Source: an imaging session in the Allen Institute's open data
# VIP cells in visual cortex respond most to the first run after a rest

VIP interneurons of the visual cortex are known as the cells that switch on when a mouse runs. In this mouse, how strongly they did so depended on the circumstances. A run that followed a quiet minute drove them strongly. A run at the same average speed, begun soon after another, drove them only weakly. Around the fastest sprints they fell back almost to their resting level. Their activity reflects what came before a run as well as the movement itself.

This came to light because the mouse gave up its task. It worked for eight minutes, then spent most of an hour alternating between sitting and running while the pictures went on flashing. The same cells carried a second signal, a climb in activity whenever a picture failed to appear. That signal was larger after the mouse quit, and its strength in a cell said little about that cell's response to running.

## The circuit and the experiment

VIP cells are inhibitory neurons named for the vasoactive intestinal peptide they make. Other work has shown that they mainly inhibit somatostatin cells, which inhibit both the excitatory pyramidal cells and the VIP cells in return. An active VIP population can therefore release pyramidal cells from inhibition. VIP cells are excited through nicotinic receptors when the basal forebrain releases acetylcholine (Alitto and Dan, 2013), and their activity is almost always positively correlated with running (Dipoppa and colleagues, 2018). They prefer weak visual stimuli and are suppressed by strong ones (Millman and colleagues, 2020).

This session followed 83 VIP cells, a few perhaps seen only as dendrites, in one seven-month-old male mouse for 75 minutes, by two-photon imaging of the calcium indicator GCaMP6f. Forty-two lay in primary visual cortex (V1) and 41 in the neighbouring lateral visual area (LM), at three depths in each area between 144 and 302 micrometres. Activity is given as the percentage by which fluorescence exceeded each cell's baseline, averaged over all cells unless stated otherwise. The baseline includes background light, so the percentages understate the true changes.

The mouse was head-fixed and free to run. A natural image appeared for a quarter of a second every three quarters of a second, with grey in between, and licking when the image changed earned water. About one flash in 27 was omitted, never just before a change. The eight images were not the ones used in training, but the mouse had seen them in five earlier sessions. Five minutes of grey screen came before and after the hour of images, and a repeated film clip closed the session.

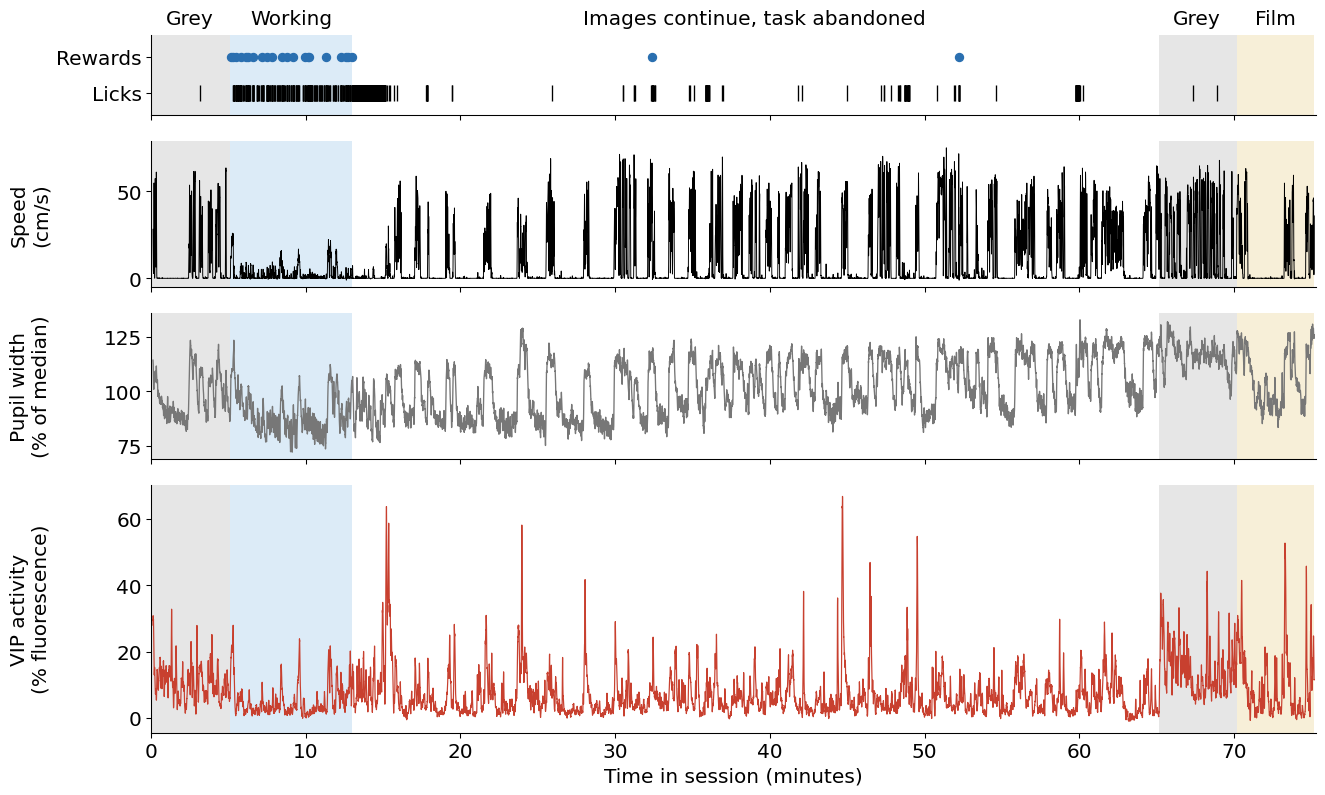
In the first eight minutes of images the mouse received five free rewards and caught 16 of 22 changes, although it also often licked too early. It then touched the spout about 320 times in two and a half minutes without earning anything, and stopped trying. Over the remaining 50 minutes it caught 2 of 282 changes. In that time it made 38 bouts of stop-and-go running, typically 26 seconds long and separated by rests of 8 to 114 seconds. The pupil widened with the bouts very regularly. The VIP population was far less regular, surging in some bouts and barely moving in others.

## Recent running weakens the response to the next run

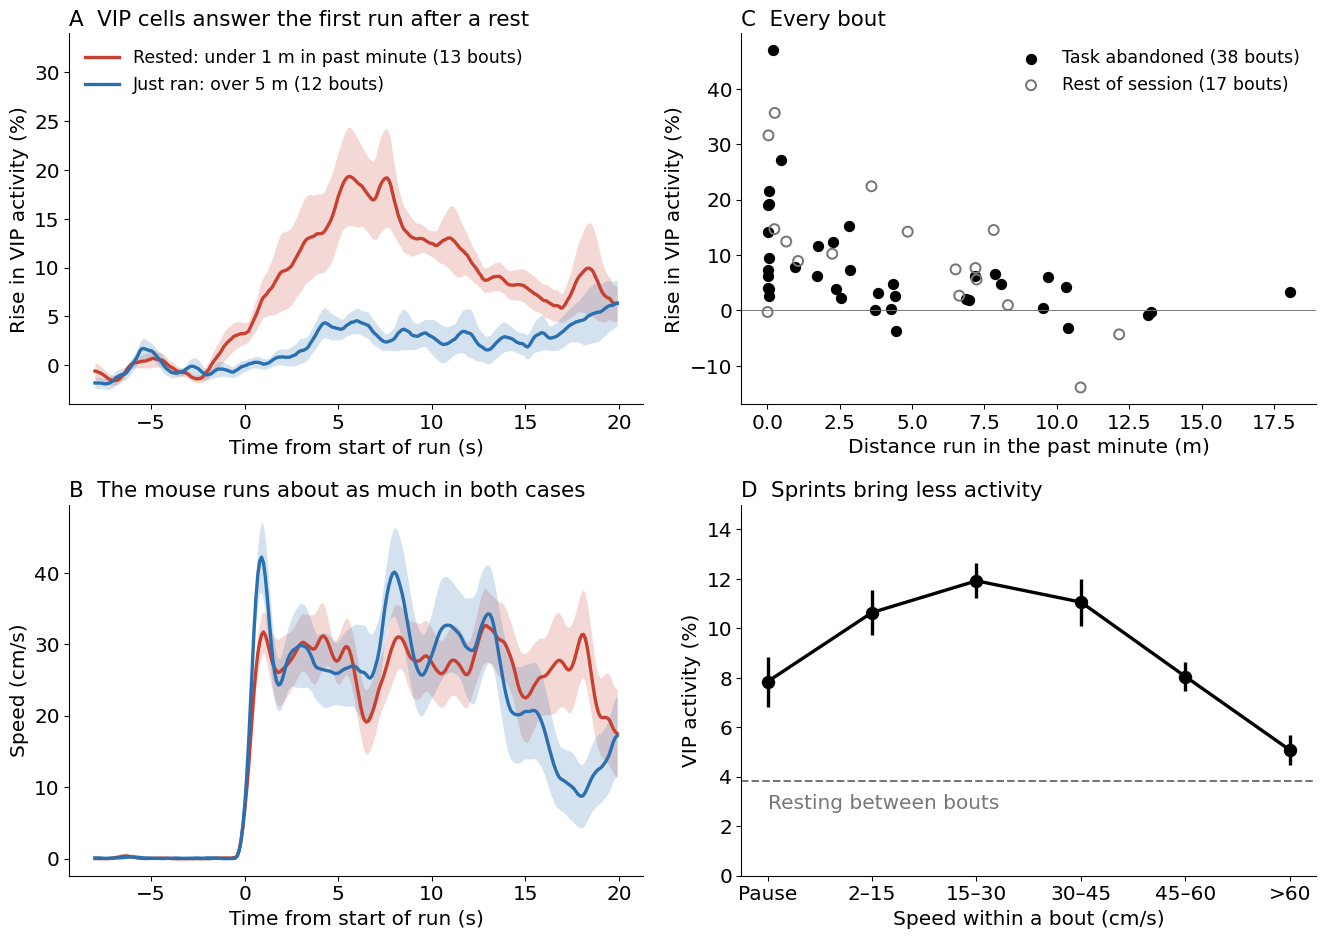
On average the cells behaved as expected. The start of a run raised activity in 53 of the 83 cells and lowered it in seven. The rise was slow, peaking five to six seconds after the first step, and very unequal: 8% in the median responding cell and 68% in the strongest.

Its size depended on the preceding minute (panels A to C; shading and bars show standard errors). When the mouse had covered less than a metre in that minute, activity rose by 14.5% over the first eight seconds of the run. After one to five metres it rose by 5.1%, and after more than five metres by 2.6%. A few very large surges lift the first figure, but the medians still differ more than threefold, 9.5% against 2.7%. Of the 53 cells that running excited, 52 responded more after rest.

Across the 38 bouts, the rank correlation between recent distance and response was −0.60. The 17 bouts from the rest of the session leaned the same way but are a poor test, because those that followed recent running fell mostly on the grey screen, where the cells were already active. V1 and LM both showed the effect, and their responses varied together from bout to bout (0.72), which suggests a common cause.

The weak responses were not a ceiling effect, since the cells started from the same level in both cases, about 4%. Average speed was also alike, 27 centimetres per second after rest and 29 after recent running. The correlation stayed at −0.51 with time in the session, average speed, omitted images and sideways brain movement allowed for. The tissue surrounding the cells contributed less than a tenth of the running signal.

Arousal is harder to separate, and may be part of the explanation. The pupil reached the same width in both kinds of run, but after a rest it started about 8% narrower and so had further to go. Allowing for the pupil as well as time and speed cut the correlation to a borderline −0.32. The cells may thus be reporting how large a step in arousal the animal has just taken, although the pupil predicted little once recent running was known.

The response also tended to fade within a run. In the 22 longest bouts, the ten most strongly driven cells fell from a rise of 38% near their peak to 20% about 15 seconds later, while speed and pupil held steady. The whole population fell in similar proportion, though less reliably, and late in long bouts was still nearly twice as active as at rest.

Other work offers two possible mechanisms. Noradrenaline axons in cortex are active as walking begins and then decline, whereas acetylcholine axons stay active throughout, as the pupil stays wide (Reimer and colleagues, 2016). These VIP cells might follow the transient input. Alternatively, they might receive steady acetylcholine through receptors that desensitise and need tens of seconds to recover. Both are guesses. In somatosensory cortex, neurons in general respond equally to two closely spaced runs, and it is the astrocytes that fail on the second (Fedotova and colleagues, 2023). In this respect the VIP cells resembled astrocytes.

## The cells are less active around the fastest running

Within bouts, VIP activity rose with speed and then fell (panel D). It stood at 3.8% during rest and 11.9% at 15 to 30 centimetres per second, but at only 5.1% above 60 centimetres per second. Eighty of the 83 cells were less active in sprints than at moderate speeds, although the pupil was just as wide. Both grey-screen periods showed the decline at high speed, so it did not require images. During the film it was weaker.

Most of the decline belonged to the spells in which the mouse sprinted, rather than to the moment of sprinting. Activity was already low before a sprint began and stayed low afterwards. Moderate running within four seconds of a sprint gave only 7.6%, against 12.8% at other times. Within single bouts, at comparable times from the start, sprints still brought less activity in 17 of 23 cases, but only by one to three percentage points. The mouse reached higher peak speeds when it had run recently, yet peak speed and recent running each predicted a weak response when the other was held constant (−0.54 and −0.39). The two effects overlap, and neither accounts for the other.

A hard sprint could push cells out of focus, and the quietest cells did dim slightly below their resting level, by about half a percentage point. That is small beside the whole decline, and sideways brain movement was no greater in sprints than at moderate speeds. A mostly neural cause therefore seems likely, though movement in depth was not measured. One guess is that a spell of intense running recruits enough somatostatin cells to inhibit the VIP cells. Somatostatin cells are known to become more active with running in front of a lit screen (Dipoppa and colleagues, 2018).

## The images act as a brake

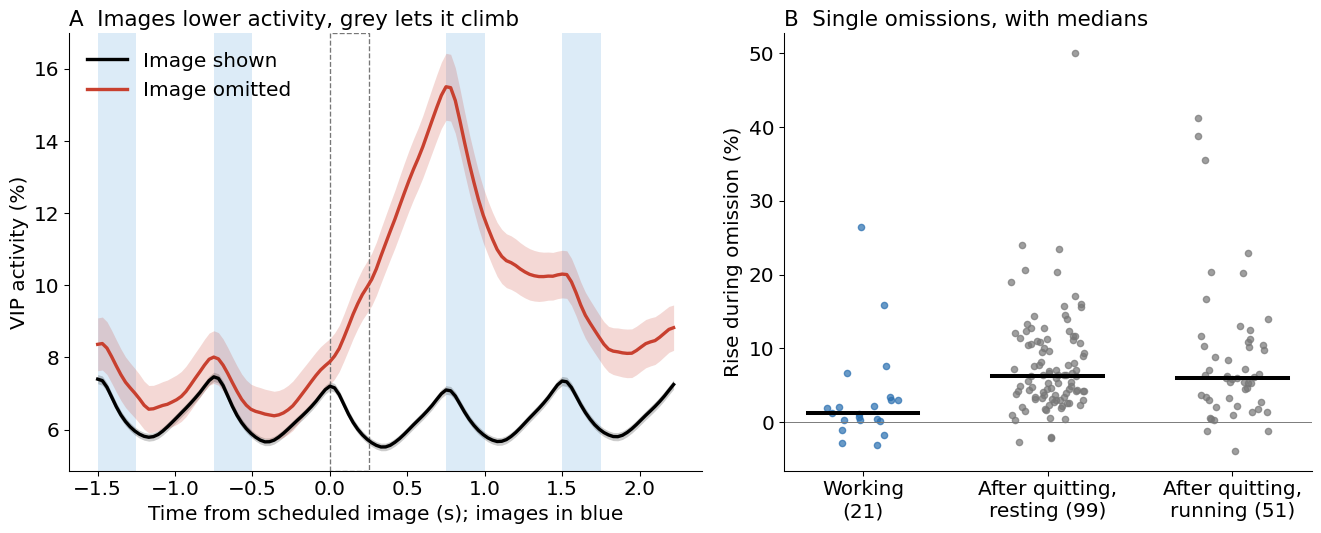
VIP cells are known to be driven by novel images but suppressed by familiar ones, and to ramp up when a familiar image is omitted (Garrett and colleagues, 2020). After five earlier sessions with these images, the cells were firmly in the familiar mode. A repeated image lowered activity in 62 of the 83 cells. It raised activity in only five, all at the shallowest depth of their area. Firing, as estimated from the calcium signal, dropped by about 80% within 150 milliseconds of image onset and recovered through the grey interval.

When an image was omitted, the recovery simply continued until the next image cut it off (panel A). Seventy-two cells took part, and the population rose by 7.0%. The climb was already under way before the image was due, so it need not signal a violated expectation. Electrical recordings in this task show a similar uninterrupted ramp in visual cortex (Nitzan and Buzsáki, 2025). The simplest guess is that each image recruits inhibition, perhaps from somatostatin cells, and the VIP cells escape as it wears off.

Stimulus history made small differences. An image that differed from the previous one suppressed the population less than a repeat did, a dip of 0.3% against 1.0%, and six cells showed this individually. The size of an omission ramp did not depend on the time since the last omission, or on which image was missing. The pattern across cells held only a faint trace of that image, identifying it on 20% of held-out omissions where chance is 12.5%.

## The omission ramp was larger after the mouse stopped working

If the ramp expressed attention to the task, it should have been largest while the mouse was playing for water. The opposite happened (panel B). The median ramp was 1.2% for the 21 omissions in the working period and 6.1% for the 150 after the mouse had quit. The eight during the fruitless licking in between gave 2.8%. Seventy-four of the 83 cells had larger ramps after quitting than during work.

Running does not explain this. After quitting, the median ramp was 6.3% during rests and 6.0% during bouts. It showed no trend over these 50 minutes and was unrelated to the distance run in the previous minute. Whatever weakened the response to a second run thus left the cells fully able to respond to an omission, which argues against general fatigue of the cells or their indicator.

The link to engagement is less secure than the difference itself. The mouse quit only once, so working cannot be told apart from being early in the session. Indeed, the ramp began to grow while the mouse was still earning water, from a median of 0.8% in the first six minutes to about 7% for the six omissions of the last two. The mouse also licked more and had a narrower pupil while it worked, although the difference persisted in the few omissions matched for both. Background activity was no lower during work than in later rests, so a simple lack of excitation seems unlikely. One guess is that the inhibition left by each image lasted longer early on. What the session does show is that a large ramp does not require an animal that is performing the task.

## Running and omissions favour different cells

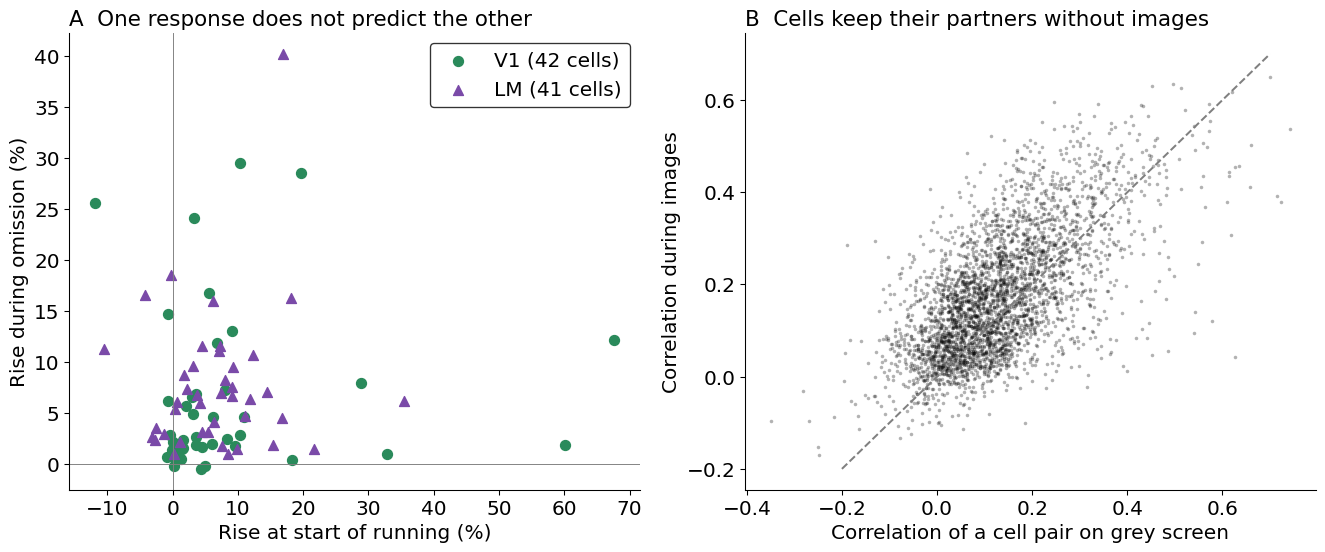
Forty-six cells responded to both running and omissions, but the strength of one response said almost nothing about the other (panel A). Each was a stable property of the cell: separate halves of the events ranked the cells alike, with correlations of 0.90 for running and 0.87 for omissions. Between the two responses the correlation was only 0.15, indistinguishable from zero.

The ten best running cells, chosen on half the events and measured on the other half, rose by 31% with running and 8% with omissions. The ten best omission cells rose by 6% with running and 23% with omissions. The cells formed a continuum, with no gap dividing it into two classes. Their ranking for running largely carried over to the grey screen (0.63).

The unchanged median ramp during running also concealed opposing effects in single cells. Running enlarged the omission ramp in eight cells and shrank it in four. Across the population, cells that running excited more tended to gain more (0.49).

Each VIP cell therefore appears to have its own weighting of two inputs, one tied to behavioural state and one to the removal of the image. VIP cells are known to comprise several molecular subtypes, which could differ in their receptors or in how much inhibition they receive. This recording cannot identify subtypes.

## Without images the cells are more active and keep their partners

If images are a brake, a blank screen should release the cells for as long as it lasts. It did. Activity averaged 6.3% in the last five minutes of images and 14.6% in the five minutes of grey that followed, with much the same amount of running. Seventy-seven cells increased, and activity was still raised in the fifth minute. Running added nothing here: the cells were more active in the brief rests than on the move, about 17% against 14%.

With the mouse sitting still, the opening grey screen gave 10.0%, against 4.1% during the later images at the same pupil width. An omission may be the start of this same release, but with an overshoot. In the sitting mouse the ramp passed the opening grey level by about a quarter, and was still climbing when the next image came.

Spontaneous activity also had much the same structure as activity during images (panel B). Pairs of cells that fluctuated together on the grey screen did so during the images too, over and above their common rhythm with the flashes. Across 3,403 pairs the two patterns correlated at 0.63, and at 0.61 with running, pupil and brain movement allowed for. Grey-screen partnerships also predicted which cells varied together from one omission to the next (0.51).

The coupling was weak and partly local. On the grey screen, cells at different depths in one area correlated at 0.18 when they lay nearly above one another, and at 0.10 when they were far apart. Pairs split between V1 and LM also correlated at 0.10. This fits a broadcast input reaching both areas, with shared local input or local connections added on top.

## The V1 and LM sites share the running signal but differ in visual responses

Running recruited the two areas equally, exciting 26 of 42 cells in V1 and 27 of 41 in LM. Omissions recruited nearly every LM cell, 40 of 41, against 32 of 42 in V1, with median rises of 6.4% and 2.6%. Yet V1 held four of the five strongest omission cells, so the mean ramps were alike, and the grey screen released both areas about equally. The film gave a clearer difference: 32 V1 cells followed it consistently across its ten repeats, against 16 in LM, although most did so weakly.

VIP cells in V1 may be tied more closely to the moment-to-moment content of the scene. This is tentative, because each area was sampled at one site, and the two may have viewed different parts of the film. The omission difference depended on depth. From shallowest to deepest, the V1 medians were 1.9%, 5.1% and 2.7%, and below the shallowest depth the two areas could not be told apart.

## What this suggests about the circuit

In this one mouse, VIP activity reflected two influences with very different time courses. Familiar images pressed it down within a fraction of a second and released it almost as quickly. The start of running pushed it up over several seconds, by an amount that depended on the past minute of behaviour.

If these cells disinhibit pyramidal cells as other work indicates, that disinhibition should be strongest when the scene goes blank or when a rested animal starts to move, and weak during repeated or very fast running. Neither somatostatin nor pyramidal cells were recorded here, so this remains a prediction. It implies that two runs at the same speed, with equally wide pupils, could leave the visual cortex in quite different states.

